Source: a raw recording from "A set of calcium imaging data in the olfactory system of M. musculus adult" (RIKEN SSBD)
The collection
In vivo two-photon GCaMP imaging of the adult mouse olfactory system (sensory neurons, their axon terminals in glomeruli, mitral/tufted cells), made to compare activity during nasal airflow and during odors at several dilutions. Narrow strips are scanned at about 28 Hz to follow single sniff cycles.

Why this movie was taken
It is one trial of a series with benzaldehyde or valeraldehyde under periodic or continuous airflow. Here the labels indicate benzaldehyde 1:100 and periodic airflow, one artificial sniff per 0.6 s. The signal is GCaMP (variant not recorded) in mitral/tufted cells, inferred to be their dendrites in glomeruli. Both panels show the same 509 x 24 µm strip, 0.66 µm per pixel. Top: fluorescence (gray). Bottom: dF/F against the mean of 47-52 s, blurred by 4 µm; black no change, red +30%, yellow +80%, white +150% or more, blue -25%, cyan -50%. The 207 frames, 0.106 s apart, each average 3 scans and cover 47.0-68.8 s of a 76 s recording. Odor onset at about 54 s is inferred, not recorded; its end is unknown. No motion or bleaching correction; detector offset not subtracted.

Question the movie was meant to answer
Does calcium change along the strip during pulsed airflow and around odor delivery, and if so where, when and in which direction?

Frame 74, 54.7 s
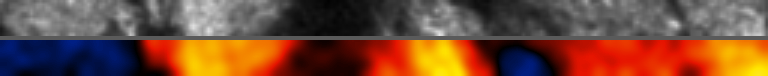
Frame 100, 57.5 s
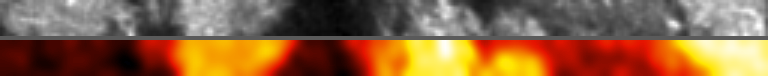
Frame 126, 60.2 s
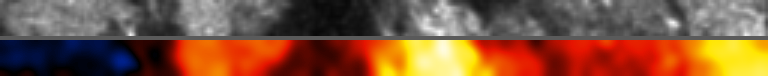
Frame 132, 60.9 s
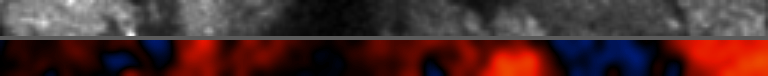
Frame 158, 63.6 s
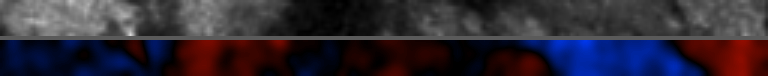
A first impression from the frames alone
Odor shifts one tuft to a late sniff phase that partly outlasts the odor. Seen: before odor the small tuft swings strongly and rises no later than its neighbors. At 54.7 s it is still slightly below baseline while the central tuft surges, and it fills only by about 55.1 s. During odor it peaks about 0.17 s after the central tuft. Afterward its swing is much smaller, and it fills as neighbors empty (65.4, 66.6, 68.4 s). The notes report the same in a repeat benzaldehyde trial but not in a valeraldehyde trial. Inference: slow clearance cannot make it rise while neighbors fall, so late sensory input or early inhibition followed by release is needed. Persistence into plain airflow suggests either a lasting circuit change or residual odor on that receptor. Glutamate onset is known to vary between tufts (PMC8059884).

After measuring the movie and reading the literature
Benzaldehyde leaves one tuft's airflow rhythm inverted
In one mouse, one small glomerular tuft lit up late in each sniff during benzaldehyde, and in the 8 seconds recorded after the odor its small remaining rhythm ran roughly opposite to its neighbours', in 2 of 2 pulsed-air benzaldehyde trials and in 0 of 2 valeraldehyde trials; the cause is untested.

Not tested: sensory axons, inhibition, blanks, lower dilutions, raw scans. The cause is therefore open, and everything below concerns one tuft in one strip.

Each artificial sniff makes the dendritic tufts brighten almost together. Before odor the small tuft swings most and leads the central tuft by 20-33 ms. During benzaldehyde it lags by 176, 179 and, in continuous airflow, 246 ms: 3 of 3 trials. In valeraldehyde it lags by 24, 47 and 87 ms. The lag is thus larger with benzaldehyde and does not need a baseline airflow rhythm. Its late first onset is less specific, since valeraldehyde in continuous air also gives 0.16 s. The low value as the central tuft surges is just a normal trough. Odor-specific phase shifts are the headline of the probable source paper, recalled but not readable.

After odor, the first reader's account needs changing. The tuft does not keep its odor phase. In 2 of 2 periodic benzaldehyde trials, and in 0 of 2 valeraldehyde trials, its weak rhythm sits about half a cycle from its own baseline: 303 ms [239-363] and 305 ms [278-344] of 598. The rhythm exceeds off-frequency noise in both (0.052 against 0.031; 0.098 against 0.033), and the four half-tuft windows agree. Control windows move 46 ms or less.

Evidence against: trial 19's anticorrelation is not significant (p 0.27; trial 20 p 0.001). Its early lags, 236 and 218 ms, lie between odor phase and antiphase. Using the left region as clock reduces the shift to 254 and 266 ms. A short window in continuous air gave 0.10 without any pulses, though the whole window gives 0.026.

Slow clearance alone cannot lag this far. A fit by baseline and odor rhythms needs a negative baseline term and almost no odor term. That suggests, but does not show, that puffs now bring net inhibition. Late, weak residual benzaldehyde is nearly as likely: a later low-concentration phase is not excluded, and the absence of decay over 7 s is only a mild objection. The rising mean does not separate them, because the left region rises too.

Three-scan averaging, smoothing and normalisation apply to all tufts and cannot invert one; drift, saturation and surrounding light were checked. Axial motion was not measurable. The next trial starts normally.

Nearest opened paper: PMC8059884, diverse glomerular latencies of excitatory drive. What may be new is only the post-odor inversion, and the inaccessible source paper may already plot it.

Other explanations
1. Residual benzaldehyde reaching this receptor late in each puff, with longer latency at low concentration, and the mechanical response adapted: about 0.35. For: odor-specific; trial 19's early lags lie near the odor phase; only the phase of the exact odor rhythm, not a later weaker one, is excluded by the two-phasor fit. Against: the rhythm does not decay over the 7 s measured (0.046 to 0.073 and 0.087 to 0.097).

2. Sensory axon response to airflow reduced, exposing out-of-phase input or spill-over from other depths: about 0.15, untested.

3. Optical, motion or processing artefact: about 0.05. Same pulses and tuft give no inversion after valeraldehyde; lateral drift 0.3 displayed px or less in periodic trials; background subtraction no effect; axial motion not measurable.

4. Slow calcium clearance or simple low-pass filtering alone: rejected (lag above a quarter cycle). The first reader's statement that slow clearance cannot make a tuft rise while neighbours fall is too strong; it can for up to about 150 ms.

5. Lasting change across trials: trial 20 starts with normal phase and amplitude, so not seen.

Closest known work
Nearest opened: PMC8059884. Same: glomerulus- and odor-specific latency of excitatory drive to mitral/tufted dendrites, spread over 127 ms when awake; some responses return slowly after offset. Different: the passages read show no inversion of an air-driven rhythm after odor.

PMC7378796 (opened): sniff-locking and odor-evoked phase advance in putative mitral cells; a during-odor shift, not a post-odor half-cycle change.

PMC6597857 (opened) and PMC3432043 (opened): word searches gave nothing on post-odor inversion; not read in full.

PMC8578712 (abstract only): sensory versus circuit sources of timing.

Iwata et al. 2017 (not accessible): closest by title. PMC3761593, Patterson et al. 2013, odor afterimage: not in the open collection, a lead only.

Left as possibly new: only the post-odor, roughly half-cycle inversion in one tuft.

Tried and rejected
Rejected: slow decay as sole cause, saturation, lateral drift, surrounding light, ROI choice, clock error (first fit at 0.6025 s drifted; redone at 0.5985 s with four internal clocks), a post-odor rhythm at noise level. Withdrawn from my first version: the low value at odor onset as a hint of inhibition (it is a normal trough), and the rising plateau as support specific to this tuft.

Did not support the reading: trial 19 anticorrelation not significant (p 0.27); half-cycle figure shrinks to 254 and 266 ms with the left region as clock; Val continuous first onset also late (0.16 s).

A short-window fit in Bz continuous late gave amplitude 0.10 with no pulses present, as large as trial 20's; over the whole post-odor window it is 0.026. So short-window amplitudes of this tuft are unreliable.

Could averaging or display have made it? Three-scan averaging leaves 5.6 samples per sniff, shared by all tufts, so it cannot invert one tuft; it limits timing detail and blurs onsets. Grey-panel smoothing and 8-bit gamma lower contrast but not sign. Excerpting ends at 68.8 s, so recovery was not seen. dF/F normalisation scales amplitude, not phase.

